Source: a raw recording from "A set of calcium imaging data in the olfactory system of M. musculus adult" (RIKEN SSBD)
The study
In vivo two-photon GCaMP imaging of the adult mouse olfactory system (sensory neurons, their axon terminals in glomeruli, and mitral/tufted cells), comparing activity during nasal airflow and during odors at several dilutions.

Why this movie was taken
It is one trial of a series pairing benzaldehyde or valeraldehyde (1:100) with continuous or periodic airflow. Here: benzaldehyde, continuous airflow, both inferred from file labels; the odor itself may be pulsed. The tissue is the olfactory bulb, mitral/tufted cells, inferred to be dendrites in glomeruli; GCaMP variant not recorded. Both panels show the same 509 x 24 µm strip, 0.66 µm per displayed pixel (enlarged 3x). Top: gray fluorescence, fixed contrast. Bottom: dF/F against the 47-52 s mean: black no change, red +30%, yellow +80%, white +150% or more, blue -25%, cyan -50%. 207 frames, 0.106 s apart, each the mean of 3 scans, cover 47.0-68.8 s of a 76 s recording. Odor onset is not recorded; about 54 s is inferred from other trials' signal timing. The strip is narrow; blurring limits fine detail, detector offset is not subtracted, and motion and bleaching are uncorrected.

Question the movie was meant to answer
Does fluorescence along the strip change around the inferred odor time under continuous airflow, and if so where, when and in which direction?

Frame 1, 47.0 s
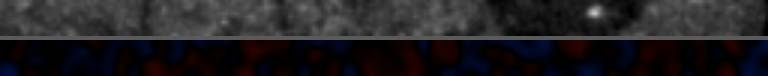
The mitral and tufted cells, the output neurons of the olfactory bulb, are at rest or steadily active in this stretch, with no coordinated calcium response. GCaMP reports their calcium, which rises when synaptic input and spikes open calcium channels. Their fine dendrites probably make up the evenly fluorescent neuropil, and the faint dark seams may be borders between glomeruli. A dim gap about 100 µm wide interrupts it, perhaps tissue between glomeruli, a vessel, or a glomerulus with little labelling. The compact bright spot inside could be a small soma or a dendrite cut in cross-section; its brightness alone does not show activity, since expression and resting calcium also set it.

In other work, each glomerulus collects axons of sensory neurons sharing one odorant receptor, so an odor drives some glomeruli, while local interneurons can suppress others. Many sensory neurons also respond to airflow pressure, so bulb activity often follows the breathing rhythm. Steady flow should remove much of that rhythm, and the trial asks what benzaldehyde then adds: excitation, inhibition or nothing.

At 47.0 s, probably some seven seconds before odor, dF/F shows only weak, scattered rises and dips that respect no glomerular outline, as expected from noise around baseline.

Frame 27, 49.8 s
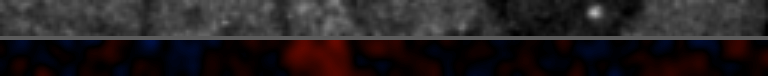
One patch of mitral/tufted dendrites is fluctuating on its own before the inferred odor time. The patch, about 45 µm wide and abutting one of the dark seams, falls about 10% below its mean at 48.4 s, rises by about 7% at 48.9 s and by about 10% at 49.8 s, while its neighbours stay near baseline. The neuropil beyond the dim gap rises by about 5% near 48.0 s, out of step with it. Such sharply bounded, separate changes argue against motion or a strip-wide brightness shift, and they support the seam as a glomerular border.

So the resting bulb does show coordinated activity, small but confined to single glomerular territories. In other work, the dendrites of one glomerulus share sensory input and are coupled by gap junctions and glutamate spillover, so they tend to activate together. The peaks come at irregular intervals of about 0.7-1 s. Under periodic airflow in the same series, other territories swing strongly every 0.6 s while this patch barely follows, so spontaneous bursting is likelier here than airflow-driven input. The dip need not be inhibition, because a baseline averaged over such bursts lies above the troughs.

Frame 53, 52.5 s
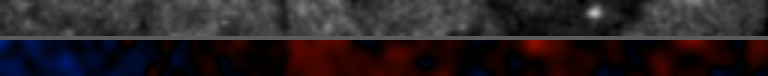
The mitral/tufted dendrites keep fluctuating in glomerulus-sized groups, still about 1.5 s before the inferred odor time. In the patch beside the seam, GCaMP falls from its 49.8 s peak to about 10% below the mean by 50.0 s, so that rise was a brief calcium transient. The patch rises again by about 9% at 51.3 s, dips by about 6-8% at 51.5 and 51.9 s, and rises by about 8% at 52.5 s. This time a weaker rise of about 3-7% reaches through the neighbouring neuropil and into the dim gap, yet still stops sharply at the seam. Meanwhile, the territory at the opposite end of the strip dips by about 4%, barely beyond its usual scatter.

Probably neighbouring glomeruli share some spontaneous or residual airflow-driven input at one moment and not at another. The opposite dip is too small to interpret as inhibition. Tissue movement is an unlikely cause, since landmarks hold steady. Because such changes precede the expected odor, benzaldehyde must produce something larger or longer-lasting to count as a response.

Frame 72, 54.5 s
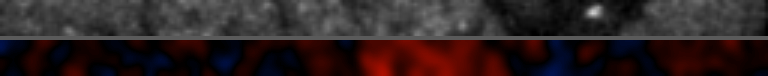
The mitral/tufted dendrites between the seam-side patch and the dim gap now activate as a unit, the first candidate for an odor response. About 100 µm of neuropil stays near baseline through 54.4 s, then rises by about 12% at 54.5 s, half a second after the inferred onset, and brightens in raw fluorescence too. The seam-side patch, which dipped about 5% below its mean at 53.1 s, barely joins in, and the territories beyond the seam stay scattered around baseline. The neuropil beyond the gap rises by about 5%; it had already shown a brief rise of about 10% on its own at 53.0 s.

The newly active neuropil and the seam-side patch rose together at 52.5 s, but now separate sharply, so they are probably neighbouring glomeruli that sometimes share input, with a border the dark seams do not mark. Benzaldehyde-sensitive sensory axons may be driving the newly active one. The rise is well above this territory's own earlier scatter of a few percent. However, other glomeruli fluctuated spontaneously by about 10%, so only persistence or further growth would favour odor.

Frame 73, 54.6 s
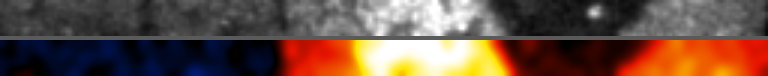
Benzaldehyde is now probably driving a strong, selective volley into the bulb. Within 0.1 s, the mitral/tufted dendrites that led at 54.5 s jump from about +12% to roughly +130%, and to 150% or more in their core, so that earlier rise was probably the foot of this response. It far exceeds every pre-odor fluctuation. Such speed suggests near-synchronous sensory input, with shared excitation within the glomerulus recruiting its dendrites together.

The seam-side patch rises less, about 30%, and the neuropil beyond the dim gap about 45%, as if their receptors bind the odor less well or their input arrives later. The step between neighbours supports the unmarked border. The gap changes little, and its bright spot shows no clear activation.

Across the seam, some 185 µm of neuropil reads about 3% low together, with landmarks in place. That is no larger than its earlier scatter, so it cannot yet be called suppression; if it deepens, loss of ongoing input or lateral inhibition would be the candidates.

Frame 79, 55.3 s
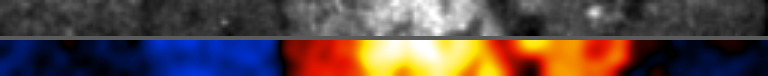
Benzaldehyde, probably, now excites four adjoining glomerular territories, each with its own time course, while those across the seam fall. The dim gap is best read as a weakly fluorescent glomerulus at rest, not a vessel or empty tissue: its interior rises by about 75% at 54.7 s and 130% or more by 54.8 s, leaving only its rims dark. The flanking territories pass 100% at 54.7 s, so their smaller rises at 54.6 s were later onsets, not weak tuning.

The neuropil beyond the gap returns to baseline by 55.3 s and the seam-side patch falls to about +25%, while the leading glomerulus stays above roughly 100%. The fast decay elsewhere suggests that its input persists, rather than GCaMP merely clearing slowly.

Across the seam, the dip deepens to about 20%. The far territory bottoms near 54.9 s and partly recovers, while the nearer one stays low. The separate timing, with landmarks in place, rules against a focus shift. Lateral inhibition is one explanation. Loss of ongoing sensory input is at least as likely: in other work, calcium suppression in mitral/tufted cells was nearly always matched by a fall in the glutamate reaching them (PMC8059884).

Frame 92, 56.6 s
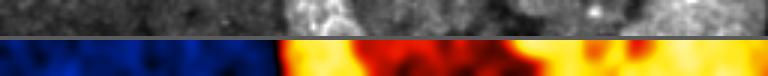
The mitral/tufted dendrites now answer in repeated bursts, probably because the benzaldehyde itself arrives in pulses. The seam-side glomerulus, the gap and the neuropil beyond it peak together at 55.5 and 56.2 s, at about 100-130%, and are rising again at 56.6 s. Between bursts the seam-side glomerulus falls to about 15-25% and the neuropil beyond the gap to about 0-5%, while the gap keeps about 35-45%. So the decay I described at 55.3 s was a trough, not the end of the response. The peaks are about 0.6-0.7 s apart, close to the 0.6 s artificial sniff of the series' periodic trials, and no such rhythm was present under the same steady flow before the odor. A pulsed odor supply explains this best. Breathing that gates the odor, or bulb circuitry, is less likely, and a flow change accompanying each odor pulse is not excluded.

The leading glomerulus hardly follows the bursts. It slides from about 110% to 20-25%, so its drive is waning rather than persisting, perhaps through receptor adaptation, reduced transmitter release or inhibition. In the series' valeraldehyde trials this same glomerulus does follow each pulse, so the failure belongs to its response to benzaldehyde.

Across the seam, the nearer territory stays 10-15% low. The far one dips during bursts and recovers between them, even exceeding baseline at 56.4 s. This opposite phase fits lateral inhibition, but also sensory input that falls during each odor pulse.

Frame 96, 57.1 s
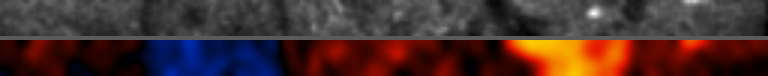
The synchronous burst peaks and ends, and its excitation collapses in glomeruli on both sides of the leading one. GCaMP peaks at 56.7 s, at about 100% in the seam-side glomerulus, 110% in the gap and 125% in the neuropil beyond it. By 57.1 s the outer two have fallen to about 10%, so their mitral/tufted dendrites probably lost their drive abruptly between odor pulses. The gap glomerulus still holds about 50%. If its sensor clears calcium equally fast, its dendrites are still receiving input, or sustaining activity through local excitation. The leading glomerulus falls from about 20% to 10% throughout, missing this burst too.

Across the seam, the far territory stays about 10% low through 56.8 s, then moves to about +5% within 0.1 s, just as the burst fades. Release from lateral inhibition fits, as does its own input arriving in opposite phase. The nearer territory stays about 10% low behind a sharp border without following the burst, so its suppression is the more continuous.

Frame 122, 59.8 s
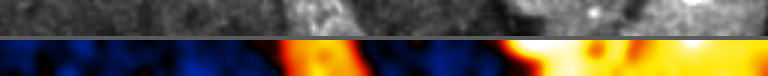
Benzaldehyde, probably, still drives rhythmic excitation, and glomeruli are diverging from one another. Mitral/tufted dendrites of the seam-side glomerulus and the neuropil beyond the gap fire five more separate bursts, peaking at 57.3, 57.9, 58.5, 59.1 and 59.7 s and falling close to baseline between them. The spacing is a regular 0.6 s, steadier than free breathing would probably be, which strengthens the case for pulsed odor. The peaks hold near 115-125% beyond the gap but sink from about 100% to 80-90% in the seam-side glomerulus, a mild adaptation. The gap glomerulus peaks with them, but its trough level has climbed from about 50% to about 70%, as if input or local excitation outlasts each pulse and accumulates.

The leading glomerulus crosses its baseline near 57.6 s and now sits about 5-10% below it. Adaptation to the odor alone would only remove odor drive, so inhibition or loss of resting input probably adds to it; bleaching is unlikely, since the far territory still exceeds baseline.

That far territory swings opposite to every burst, from about -10% to peaks that grow to about +20% at 59.4 s. Mere release from inhibition should stop near baseline, so rebound or its own airflow-driven input is likely. The nearer territory's suppression eases to about 5%.

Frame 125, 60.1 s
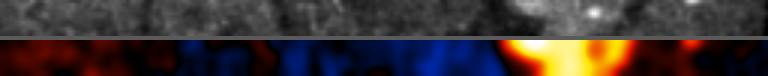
The outer two responding glomeruli lose their drive together, while the gap glomerulus, which lies between the leading glomerulus and the outermost neuropil, keeps much of its calcium. In the neuropil beyond the gap, mitral/tufted calcium falls from about 95% to 50%, 20% and then nearly baseline in 0.3 s. The seam-side glomerulus drops as fast and undershoots to about -5%, which a pause in odor input alone might not explain. Inhibition trailing the burst, or loss of resting input, may add to it.

That decay shows how quickly this GCaMP can clear. The gap glomerulus sags only from about 105% to 70% and is already back above 90% by 60.1 s, before the outer two rise again, so its plateau is probably maintained by continuing input or local excitation, assuming calcium clears similarly there.

Across the seam, the far territory jumps from about -5% to +13% in 0.1 s as the outer glomeruli start falling, then wanes. This repeats its behaviour in every earlier trough, fitting release with rebound or opposite-phase airflow input. The nearer territory drifts toward baseline, and the leading glomerulus stays about 10% low.

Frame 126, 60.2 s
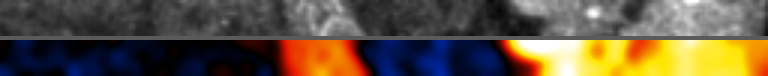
Benzaldehyde, probably, delivers another synchronous volley. Within 0.1 s, the mitral/tufted dendrites of the seam-side glomerulus leap from about -5% to +50%, and those beyond the gap from near baseline to roughly 90%, with raw GCaMP brightening to match. These glomeruli are not adjacent, so a common sensory pulse explains their joint rise better than excitation spreading between neighbours. The leading glomerulus, though flanked by active territories, stays about 5-10% low, still excluded from the bursts.

The rise comes on schedule for a burst every 0.6 s, since the last peak was at 59.7 s. Such regularity under steady flow fits a pulsed odor supply better than breathing. Whatever caused the seam-side undershoot was too brief or weak to block the next burst. The gap glomerulus adds about 15-20% to its high plateau.

Across the seam, the far territory drops from about +5% to slightly below baseline. It was already waning before this burst, so opposite-phase input may contribute alongside lateral inhibition.

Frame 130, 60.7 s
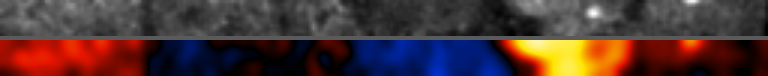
The synchronous volley peaks and ends, and the far territory across the seam then rises to its strongest level yet. GCaMP peaks at 60.3 s, at about 85% in the seam-side glomerulus and 115% beyond the gap; by 60.7 s both are close to baseline, so their mitral/tufted dendrites have again lost their drive. The gap glomerulus sags only from about 115% to 70-75%, further evidence of maintained input or local excitation, while the leading one stays about 10% low.

The far territory dips to about -8% at the burst's peak, crosses baseline at 60.4 s and reaches roughly +23% by 60.7 s. Its rise begins while the other glomeruli are still well above baseline, although slow calcium clearance could hide spiking that has already stopped. It has alternated with every burst, and its growing overshoot strengthens rebound or opposite-phase airflow input over simple release. The nearer territory does not join it, staying 0-5% low, so the two are probably separately controlled glomeruli.

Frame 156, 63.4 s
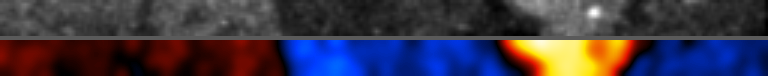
The rhythmic bursts stop, and both outer responding glomeruli enter prolonged suppression, probably because the odor train has ended. Ten bursts ran from 54.8 to 60.3 s at 0.6 s spacing, and none follows. The same number appears in a repeat trial and with valeraldehyde, as expected of a programmed six-second supply. By 61.1 s, GCaMP falls to about -23% in the seam-side glomerulus and beyond the gap. The first deepens to -28% and is still about -24% at 63.4 s, while the second has eased to about -12%. Such long undershoots imply lost resting input, perhaps from adapted sensory axons, or sustained inhibition; bleaching is unlikely, since other territories exceed baseline.

The gap glomerulus instead settles at about 90%, between its earlier peaks and troughs, and fades only a little, so its mitral/tufted dendrites no longer need the pulses. Lingering odor at a sensitive receptor or self-sustaining local excitation could maintain them. The leading glomerulus eases briefly to about -10% and then sinks to about -16%.

Across the seam, the far territory falls from about +20% to +7% without its deep swings, tying them to the bursts; rebound alone would probably fade in this way. The nearer territory rises to about +10% by 63.0 s, consistent with release from inhibition or renewed input.

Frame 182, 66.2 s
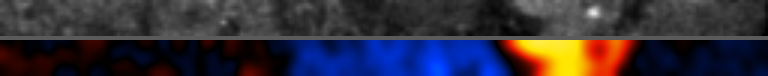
The bulb is relaxing slowly toward its pre-odor state, with each glomerulus on its own schedule and no renewed synchronous bursts. The neuropil beyond the gap recovers first, from about -12% to within 5-10% of baseline by 64.4 s, and the seam-side glomerulus climbs from about -25% to -12%. Resting input is probably returning or inhibition lifting. Across the seam, both territories sink from a little under +10% to near baseline by 66.2 s; bleaching cannot explain opposite drifts.

The leading glomerulus sinks slightly further, to about -18%. Its mitral/tufted dendrites were driven first and very strongly, so desensitized sensory axons could be withholding even resting input, though lasting inhibition would look the same. In a trial of this series with periodic airflow, benzaldehyde abolished this glomerulus's strong airflow rhythm for several seconds. That supports loss of ordinary drive without saying where it is lost.

The gap glomerulus fades only from about 85-90% to 65%, far slower than its neighbours' 0.3 s decays. Waning input from lingering benzaldehyde, or local excitation running down, fits better than passive calcium clearance, assuming similar GCaMP kinetics.

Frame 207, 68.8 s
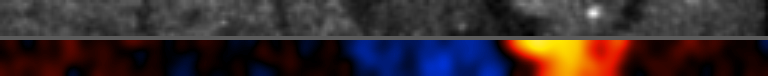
The seam-side glomerulus finally regains its resting calcium, leaving only the leading glomerulus suppressed. Its mitral/tufted dendrites, still about 15% low at 66.6 s, ease to roughly -7% by 67.7 s, then fluctuate around baseline from 68.1 s, much as before the odor. Resting airflow-driven or spontaneous input has probably resumed, or inhibition has lifted.

The leading glomerulus has risen slightly from about -18% but stays about 12% low behind a sharp border, again revealing the glomerular boundary that raw fluorescence barely marks. With territories on both sides of it at or slightly above baseline, uniform bleaching cannot explain this. Desensitized sensory axons or glomerulus-specific inhibition remain possible.

The gap glomerulus fades further, from about 65% to 55%, so its activity outlasts the last burst by more than eight seconds. The recording therefore shows lasting, bidirectional changes beginning near 54.5 s. Benzaldehyde is their probable cause: a repeat trial reproduces them glomerulus by glomerulus, and valeraldehyde under the same flow gives a different pattern. Odor timing is still inferred, and a blank pulse under this flow was not available to compare.

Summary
Each glomerulus gathers sensory axons that, in other work, share one odorant receptor. It passes their input to mitral/tufted dendrites, whose calcium GCaMP reports, while interneurons can suppress neighbouring glomeruli. Before 54 s the dendrites fluctuated by about 10% at most, chiefly in the patch beside the seam and with no regular rhythm. At 54.5-54.8 s four adjoining territories were recruited in sequence, the leading one passing +130% at 54.6 s, while two across the seam fell by up to 20%.

The four then diverged. The seam-side glomerulus and the one beyond the gap fired ten bursts, one every 0.6 s, from 54.8 to 60.3 s. They then fell to about -25%, and recovered by 68.1 s and 64.4 s respectively. The leading glomerulus did not follow the bursts: it decayed to about 20% by 56.6 s and later sat 10-18% below baseline. The gap glomerulus rode the bursts on a rising floor, held about 90% when they stopped, and was still near 55% at 68.8 s. Across the seam, the far territory swung opposite to every burst, reaching about +23% after the last, while the nearer stayed low until about 60 s.

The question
The movie answers most of this. Fluorescence changes along the whole strip from about 54.5 s, in sharply bounded territories: by 54.8 s four lie above baseline and two below. At 57.1 and 60.7 s the gap glomerulus stays high as its neighbours fall and the far territory rises. At 68.8 s the gap glomerulus is still raised and the leading one still suppressed. The flat 47-54 s stretch is the airflow-only comparison within the trial.

Benzaldehyde is the probable cause. A repeat trial gives nearly the same response in each territory, and valeraldehyde under the same flow hardly drives the gap glomerulus and makes the leading one follow every pulse. The regular 0.6 s bursts are probably odor pulses. Odor times remain inferred, and no blank-pulse trial was compared, so a flow change accompanying the pulses is not excluded. Tissue shift stayed under about 1 µm and bleaching cannot explain opposite changes in neighbours. Because the detector offset is not subtracted, the percentages understate the true changes, most of all in the dim gap.

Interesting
1. The gap glomerulus, dim at rest, stays active more than eight seconds after the last burst, here and in the repeat. Lingering odor at a sensitive receptor or self-sustaining local excitation could explain this. In other work, glutamate input to some glomeruli also returns slowly to baseline after odor ends (PMC8059884). I am confident of the persistence, but not its cause. Imaging sensory terminals alongside the dendrites, with odor concentration measured, would separate the two.

2. The leading glomerulus fires one strong volley, misses the later bursts, then falls below baseline. It follows every pulse of valeraldehyde, so the failure is specific to benzaldehyde. Under periodic airflow, benzaldehyde also silences its airflow rhythm for several seconds. Desensitized sensory axons or lasting inhibition could do this. Habituation after a 30 s odor has been traced to reduced peripheral input (PMC4585128), but the mechanism here is a guess. A dilution series, terminal imaging and local GABA-receptor block would test it.

3. Under steady flow the bulb follows ten pulses at 0.6 s, and the far territory swings in opposite phase. Mitral/tufted cells are known to follow fast odor fluctuations (PMC9145232). The opposite swing could be lateral inhibition with rebound, or sensory input that falls during each pulse. Suppressed mitral/tufted calcium is nearly always matched by reduced glutamate input (PMC8059884), which favours the second. I am sure of the alternation and unsure of its source. Glutamate imaging in the far glomerulus, valve timing, blank pulses and blocking inhibition would help.

